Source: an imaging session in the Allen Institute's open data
# The neuron that fired after the reward: motor cortex when a brain-computer interface pays anyway

One neuron in a mouse's motor cortex was given control of a water spout. The brighter its calcium signal, the faster the spout came. The mouse was rewarded on all 57 trials, although the link was weakened three times, and the chosen neuron increased its reward-time activity more than any of the 504 other cells in view.

That sounds like mastery, but the timing says otherwise. The neuron's extra activity came while the mouse was already drinking, too late to move anything. The spout would have arrived without the neuron's bursts, carried by noise in the measurement. The surrounding circuit, meanwhile, behaved like one that is waiting for a delivery. Its activity early in each trial faded, while its activity during the spout's last few steps persisted. This session shows the upper layers of motor cortex at work when reward depends only weakly on what they do.

## The circuit and the task

Layer 2/3 of motor cortex holds excitatory neurons that combine sensory, thalamic and cortical input, excite one another, and feed the deeper cells that project toward the brainstem and spinal cord. A brain-computer interface lets an experimenter declare one of them, the conditioned neuron, to be the output. In the published version of this task, mice typically raise that neuron's activity within tens of trials. Much of the spout's movement comes in the last second before reward, and most other cells change little (Daie and colleagues, 2026, bioRxiv preprint).

Here an eight-month-old male mouse expressed the calcium indicator jGCaMP8s in excitatory neurons. A single plane of primary motor cortex, 122 micrometres deep and so probably near the top of layer 2/3, was imaged 58 times a second. It held 505 usable cells. Between them lay the neuropil, the mesh of axons and dendrites whose glow reports the pooled activity of many neurons. Activity is given as a percentage change from baseline fluorescence, or as a rate of transients, the sharp calcium rises that accompany bursts of spikes.

Each trial began with the spout withdrawing and a tone sounding. Whenever the conditioned neuron's brightness exceeded a threshold, the spout could step toward the mouse. It needed 13 steps within ten seconds, after which a lick released water. The gain, meaning spout speed per unit of brightness, was cut to 53% of its starting value at trial 15, to 35% at trial 27 and to 29% at trial 41, when the water valve also began opening a third longer. The task lasted under nine minutes. One to two minutes of rest were recorded just before it and again half an hour later, after a photostimulation experiment not covered here.

Imaging and behaviour were well aligned. Step commands followed the neuron's signal by a steady 45 milliseconds or so, and a small disturbance of the image coincided with tongue contact. All measurements below come from this one session.

## 1. The spout did not need the neuron's bursts

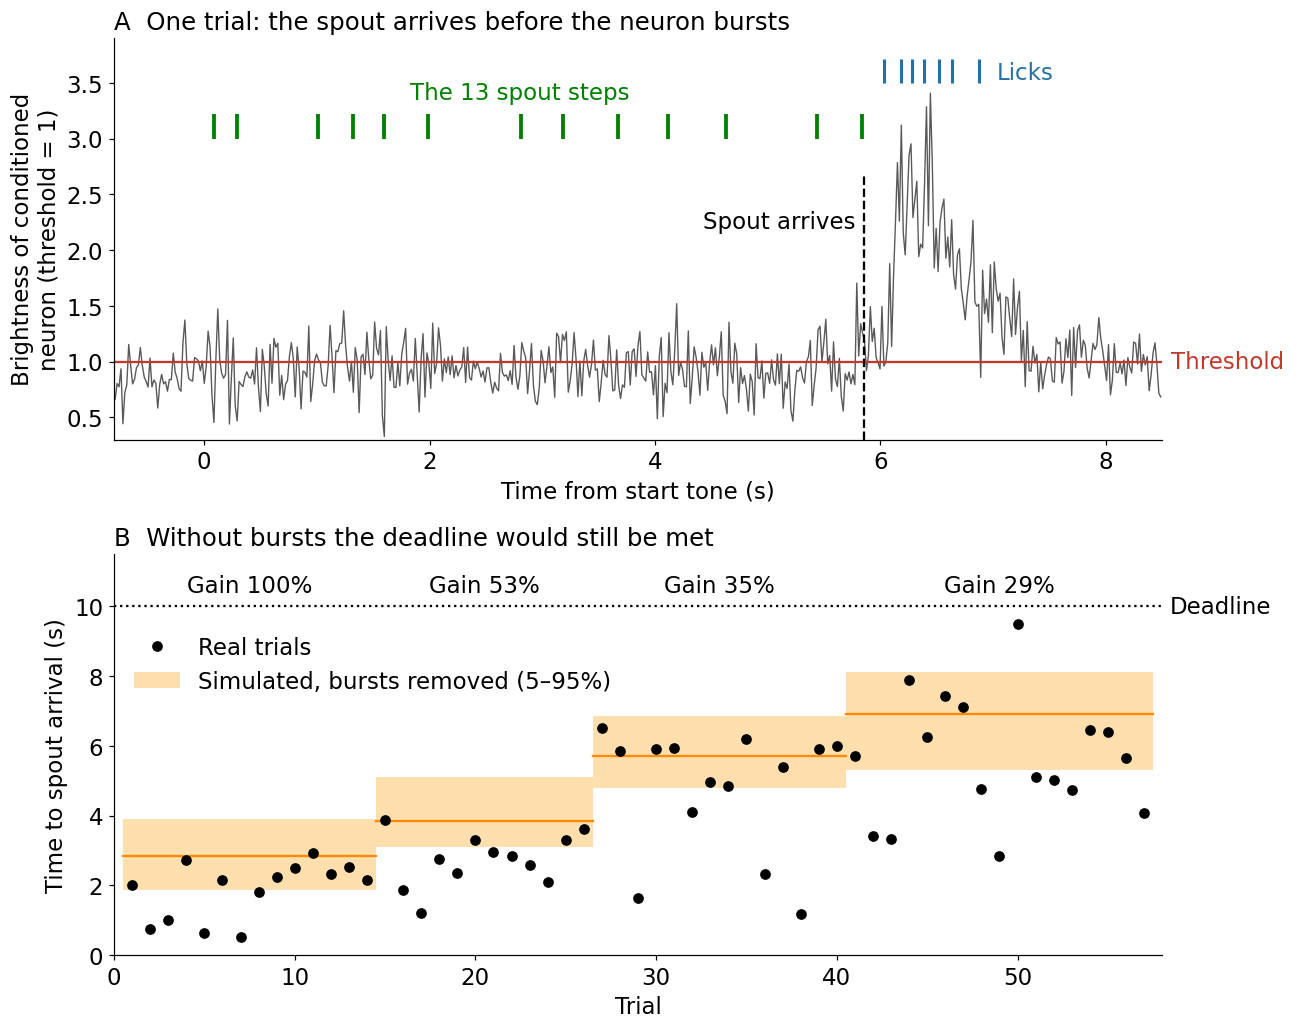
The threshold sat inside the noise. Even when the conditioned neuron showed no burst, its measured brightness jittered by about 22% and exceeded the threshold in 37% of frames. This jitter was nearly independent from one frame to the next, far too fast for calcium, so it was probably mostly photon noise. The controller responded to it all the same. Of all the steps, 61% were issued while the neuron was not bursting, and 11 trials reached the goal without any detectable burst.

A simulation of the controller, fed the neuron's real signal, reproduced the arrival times well (correlation 0.97, typical error 0.2 seconds). Fed the same signal with the bursts removed, it still met the deadline on every simulated trial at all four gains. Pure random noise of the same size succeeded too.

The bursts did help. Arrival took 3.9 seconds on average, against 5.0 without them, and a few strong bursts brought the spout in about a second. But they were no better timed than chance. The neuron's own activity, replayed from random starting moments, delivered the spout in 3.8 seconds (95% range 3.5 to 4.2). Nor did the neuron make up for the gain cuts. The median wait went from 2.2 seconds to 2.8, 5.6 and 5.7. Rewards held at 8.0 a minute through the first cut and ended at 5.8.

The wider circuit also had a hand on the spout. When the neuropil was strongly active, the conditioned neuron's burst-free signal was 9% brighter and crossed threshold in 49% of frames, compared with 32% when the neuropil was quiet. Stray light from surrounding fibres is the likely cause, though undetected single spikes could contribute. The mouse thus had three routes to water: drive the cell, activate the region, or wait.

## 2. The conditioned neuron grew most, at the wrong moment

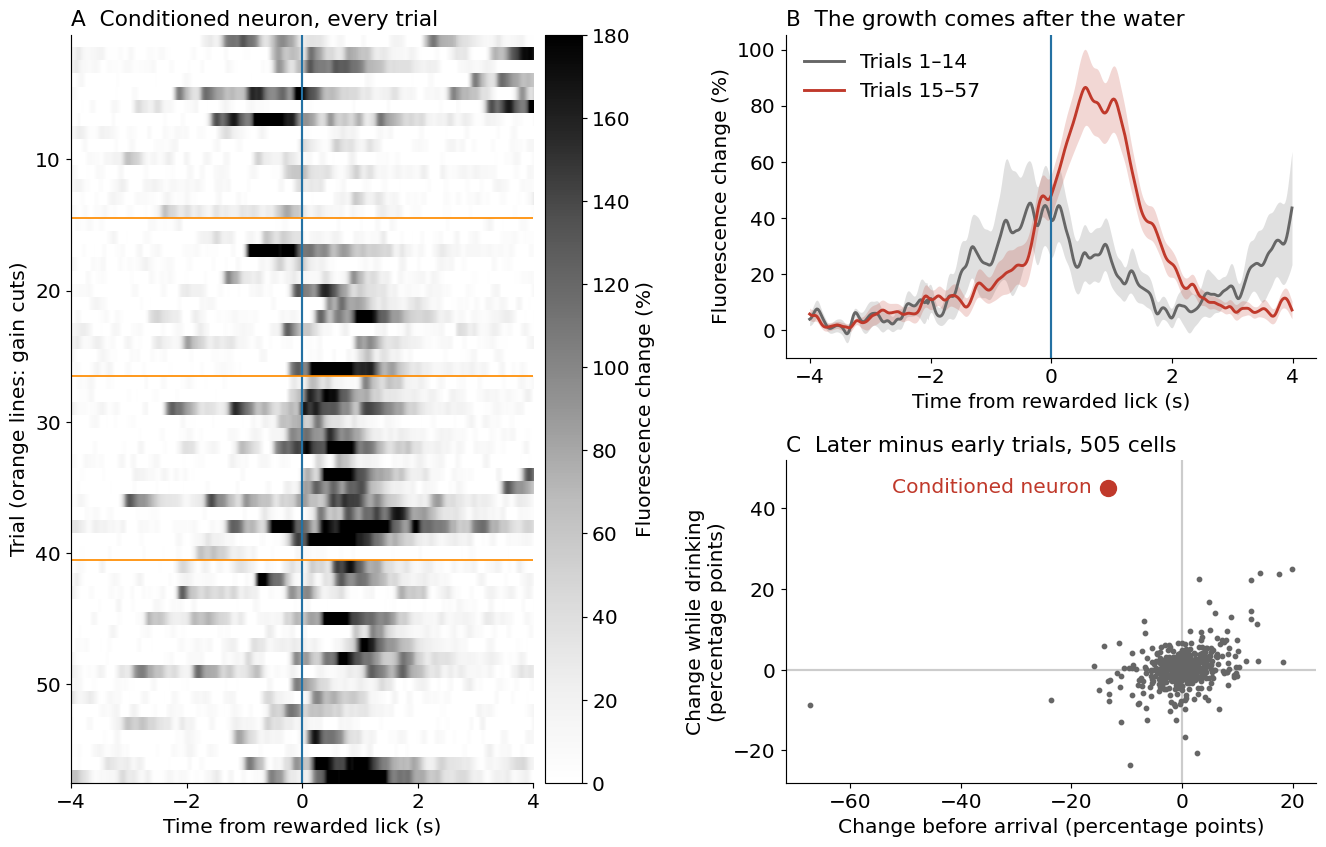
In the 1.5 seconds after the rewarded lick, the conditioned neuron averaged 27% above baseline during the first 14 trials and 71% during the remaining 43. Its later response peaked about 0.6 seconds after the lick. No other cell gained as much. The increase was about 45 percentage points, against 25 for the runner-up and 0.4 for the median cell. Relative to each cell's trial-to-trial scatter, it ranked fourth. The neuropil around it showed no such growth, so neither stray light nor a general rise in arousal is a good explanation.

The useful part of the trial showed no growth. In the last second before the spout arrived, the neuron averaged 36% early and 24% later, a difference well within trial-to-trial scatter. Across the task, the periods when the spout could move took up 43% of the time but held only 21% of the neuron's signal. The two seconds after arrival took up 22% of the time and held 57%. Some of this is built into the task, because a burst that completes the approach is still fading when the mouse drinks. Randomly timed activity, however, would give a drinking response of only about 40% in the later trials, well short of the real 71%.

The cell did not burst more often overall. It was already among the brightest and most active cells at rest, with about 14 transients a minute, and it produced 13 a minute in the task and 12 afterwards. Its late activity even had a cost, because a new trial could not begin until the cell fell quiet. In the later trials, larger drinking responses went with longer delays (rank correlation 0.51). The published study also reports lingering activity after reward and longer pauses between trials.

One guess is that reinforcement found the right cell but attached it to the wrong part of the action. The later bursts often began just before the lick, partly because a burst can itself trigger the last step: 23 started in the preceding second and 17 in the following one. Inputs active at that moment would be closely followed by water and might be strengthened. If those inputs belong to licking, the result would be a cell that fires hardest during drinking. With reward assured, little would push the burst earlier.

The evidence for learning is limited, however. The response averaged 27%, 49%, 99% and 64% across the four gain settings, so it did not climb steadily, and the early average includes a lull after trial 7. The early-to-late difference is significant if trials are treated as independent (p = 0.006), but not against a stricter comparison that allows slow waxing and waning (p = 0.14). The cell was so variable that it still came first about one time in six with the trials shuffled. A shift in how the mouse drank could also have recruited it. Its drinking response is real, but whether conditioning produced it is open.

## 3. Activity passes from approach cells to drinking cells

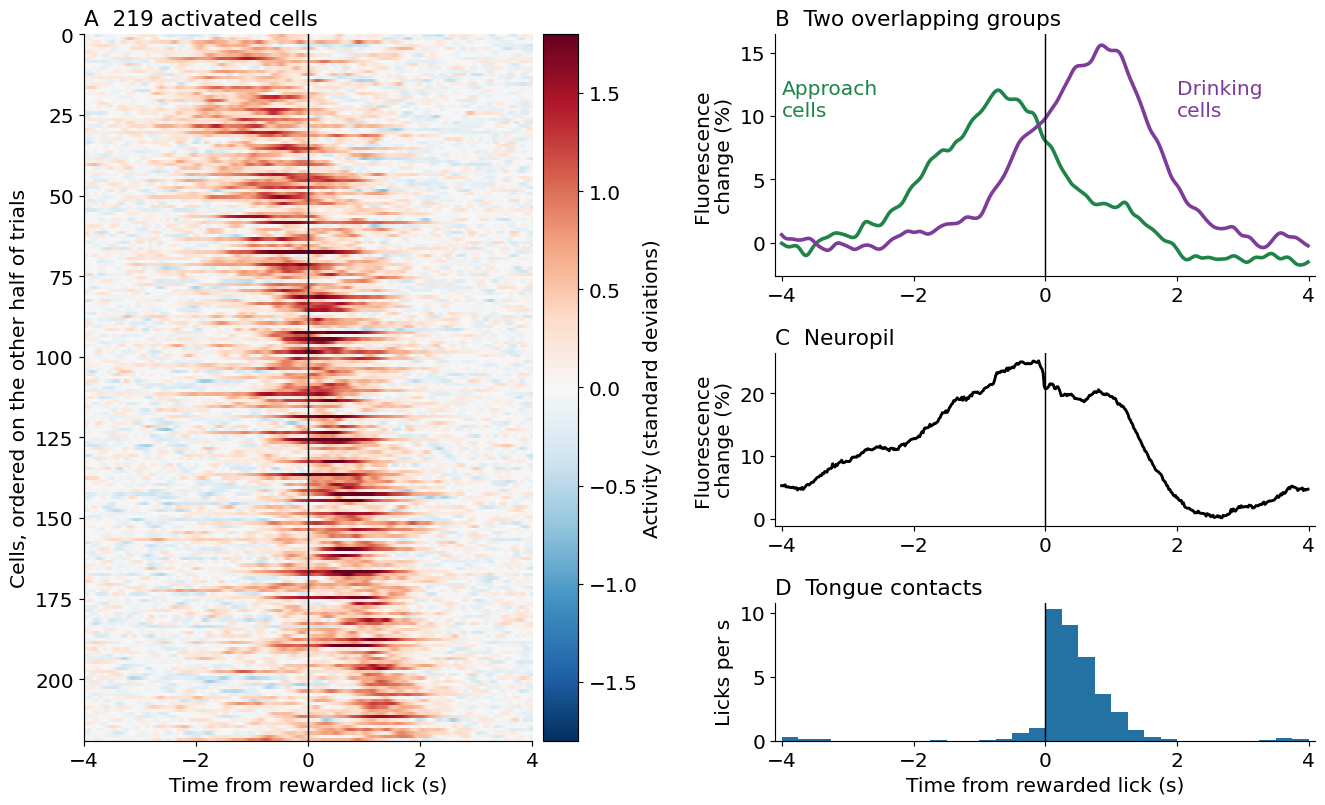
Of the 505 cells, 219 (43%) were reliably activated in the last second of the approach, during drinking, or both. This is a cautious count, with the surrounding glow fully subtracted. A milder correction gives 74%.

On average the activated cells took turns, with nine in ten peaking between 1.2 seconds before and 1.2 seconds after the rewarded lick, roughly the period used to pick them. Most kept their place in the order. A cell's average peak time typically differed by only 0.3 seconds between odd and even trials, although any single trial followed the order only loosely.

At the early end were 63 approach cells, which peaked 0.7 seconds before the lick. They had fallen to about a quarter of that peak by 0.8 seconds after it. At the late end were 98 drinking cells, which began rising before the lick and peaked 0.9 seconds after it. The rest filled the gap, so the two groups are ends of a continuum. The conditioned neuron's average response placed it among the drinking cells.

Much of the circuit was therefore engaged before the tongue touched anything. The neuropil peaked at 25% above baseline in the 0.4 seconds before the rewarded lick, and that lick followed the spout's arrival by a median of just 0.14 seconds. The mouse was ready. Movement of the brain probably explains the small, abrupt notch in the neuropil at contact, but it is a poor explanation for an orderly sequence lasting seconds.

A plausible source of the sequence is a chain of actions: bracing, reaching with the tongue, rhythmic licking and swallowing. In other work, activity in the tongue and jaw region of motor cortex encodes lick direction and contributes to small preparatory jaw movements (Mayrhofer and colleagues, 2019, Neuron). Movement signals are also widespread in the mouse brain (Wang and colleagues, 2025, Nature Neuroscience). Only tongue contacts were available here, so the approach cells could reflect preparation, touch, or licks that fell short.

## 4. The build-up follows the spout more than the clock

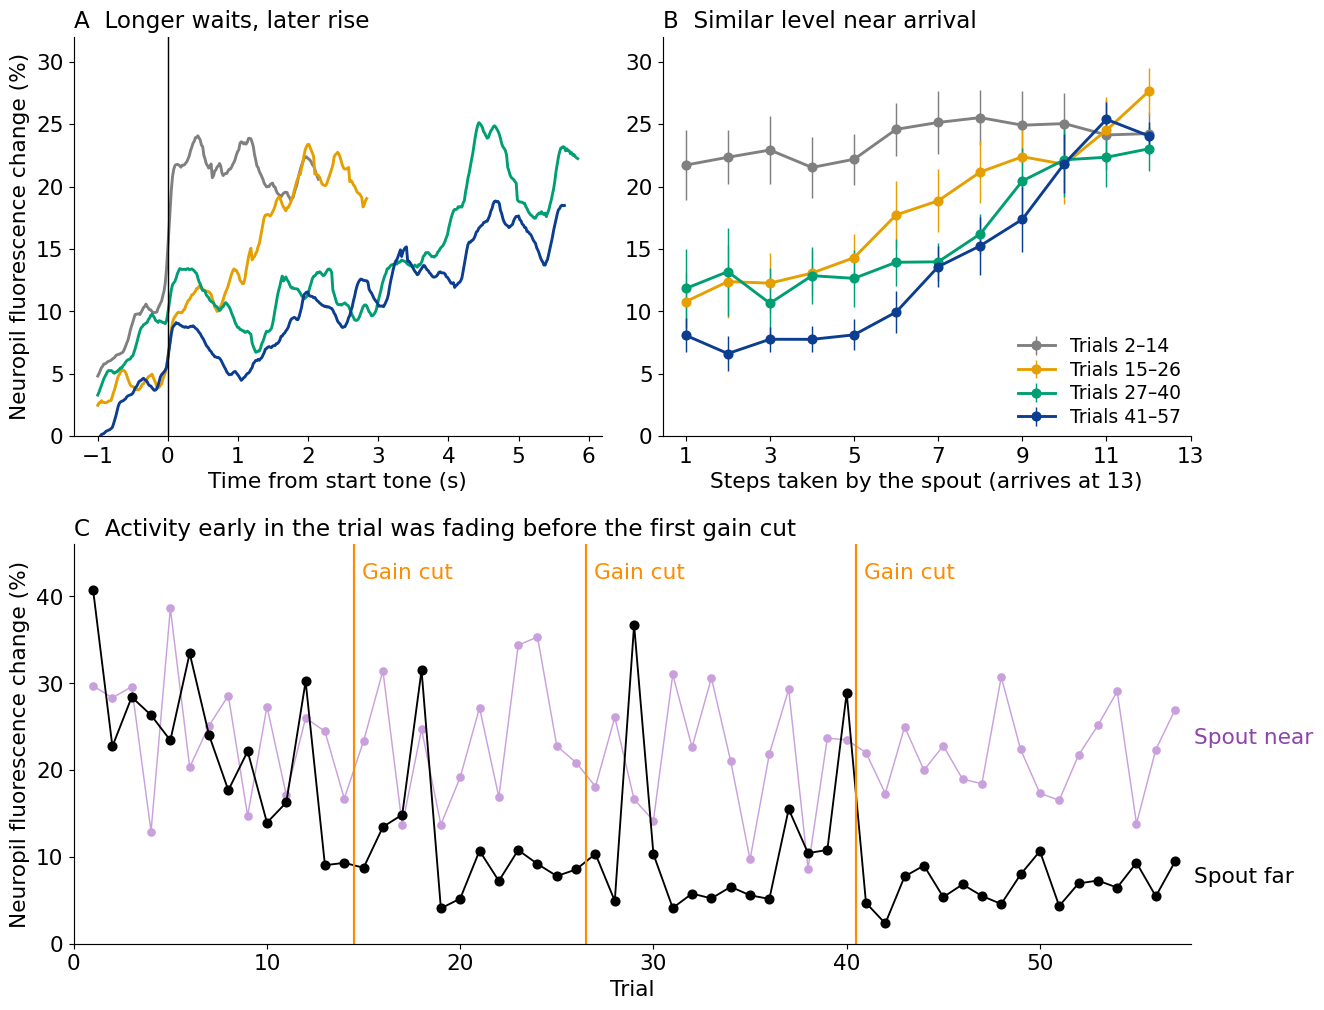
Arrival times ranged from half a second to over nine, which separates two things the circuit might track: the time since the tone and the nearness of the spout. Nearness won. From trial 15 onward, the number of steps taken predicted 34% of the variation in the cells' average activity on held-out trials. Elapsed time predicted 8%, or 14% if the clock was rescaled to the usual wait at each gain. For the neuropil, position and elapsed time predicted 30% and 8%. Position was the better predictor of the cells' activity in 32 of 43 trials.

With the spout far away, within four steps of its start, cells produced 0.8 transients a minute. With it near, after nine or more steps, they produced 2.3. The conditioned neuron's own bursts did not create this relation. With those periods excluded, position still predicted 30% of the variation and time 7%. The rise was also present on trials with no tongue contact before arrival.

The mouse probably sensed the approach. In the published apparatus, a pole attached to the spout lets the whiskers report its position, and the motor may be audible as well. Such input could release a prepared movement as the water nears. Single steps evoked no distinct neuropil response, and the time left until arrival predicted activity as well as position did. These data therefore cannot distinguish a representation of distance from the mouse's growing preparation to drink.

## 5. Activity at the start of the trial faded, beginning before the spout slowed

The build-up was absent at first. During the opening 14 trials the neuropil jumped at the tone and stayed up, averaging 21% above baseline with the spout far away and 24% with it near. Across the following three gain settings, the far value fell to 11%, 11% and 7%. The near value held at 24%, 21% and 22%.

Cell bodies showed the same pattern. With the spout far away, their transient rate fell more than fourfold from the first setting to the last, from 2.6 to 0.5 a minute. With it near, the rate fell only from 2.6 to 2.2. The neuropil's immediate response to the tone and the just-completed withdrawal of the spout shrank from 10 percentage points in the opening trials to 4 afterwards.

Much of the decline came before the gain was touched. The far value averaged 26% on trials 2 to 7 and 17% on trials 8 to 14, and the cells' transient rate fell by about 40% over the same span. On trials 13 and 14 the neuropil was already down to 9%, close to its typical level for the rest of the task. The first gain cut brought no further drop in the next four trials.

Baseline fluorescence faded by about 13% over the task, but fading would not spare one part of the trial. The mouse also kept collecting its water within about 0.2 seconds of arrival, although its licking bouts shortened from 1.1 to 0.7 seconds.

The simplest reading is habituation, or the settling of initial arousal: the start of a trial gradually ceased to stir the mouse, while approaching water still did. The mouse may also have learned that waiting was enough. Either way, the circuit went quiet in the very period when more activity could have shortened the wait.

## 6. Drinking ends in quiet, but few cells are demonstrably suppressed

Each reward was followed by a sharp fall in activity. The transient rate dropped from 2.5 per cell per minute just before the rewarded lick to 0.6 roughly two to three seconds after it, and it fell on all 57 trials. The neuropil was halfway down at a median of 1.5 seconds after the lick. Tongue contacts typically ended at 0.9 seconds, yet longer bouts did not postpone the fall (rank correlation −0.25, not significant). Contact with the spout alone therefore does not seem to set the duration of activity. Swallowing or a change of posture may mark the real end of the action.

The trough matched the rate at rest, which was 0.6 both before and after the task. The activated cells went from 0.7 transients a minute at rest to 1.7 in the task and back to 0.6. The simplest account is that drive is withdrawn, leaving the cells in their usual sparse state.

Suppression during the approach and drinking was hard to establish. Between 30 and 116 cells appeared suppressed, depending on how much neuropil glow was subtracted, but almost none dimmed in raw fluorescence during drinking. Among 139 cells active enough to judge by their transients, 48 fired more around the reward and 4 fired less, with about one of each expected by chance. Most of the apparent suppression is probably overcorrection. Real inhibition could still go unseen, since a nearly silent cell has little calcium signal to lose.

## 7. Neighbouring cells share a little activity but not a place in the sequence

Exact cell positions were unavailable, but close neighbours could be recognised because their surrounding patches of neuropil overlapped. Among the active cells, 355 neighbouring pairs had an average correlation of 0.057, against 0.031 for other pairs (p < 0.001). Both values are small, and nearly silent neighbours showed about half that excess, so part of it comes from the measurement. Shared local input could produce the rest.

Nearness said little about when a cell fired. Neighbouring activated cells peaked 0.86 seconds apart on average, and other pairs 0.89 seconds apart, an insignificant difference. Approach cells and drinking cells appear to be intermingled, so each cell's particular inputs may set its timing.

The pattern of which cells fired together was stable between the two halves of the task (correlation 0.75), in large part because cells kept their timing around the reward and followed the overall level of activity. It barely resembled the pattern at rest (0.10), but the short rest recording agreed poorly even with itself (0.18), so this does not show that the task assembles new groups.

## What the session suggests

Two changes unfolded within nine minutes. The population lost much of its activity after the tone and kept its activity at the spout's arrival. The conditioned neuron gained a large response during drinking. Neither amounted to better control of the spout.

The result does not contradict the published finding that mice can learn this task. It shows that a perfect score and a large increase in the conditioned neuron can both occur without evidence of skilled control. A testable guess follows: with the threshold raised above the noise, so that only real bursts earn water, this neuron's activity should move from after the lick to before the spout arrives.

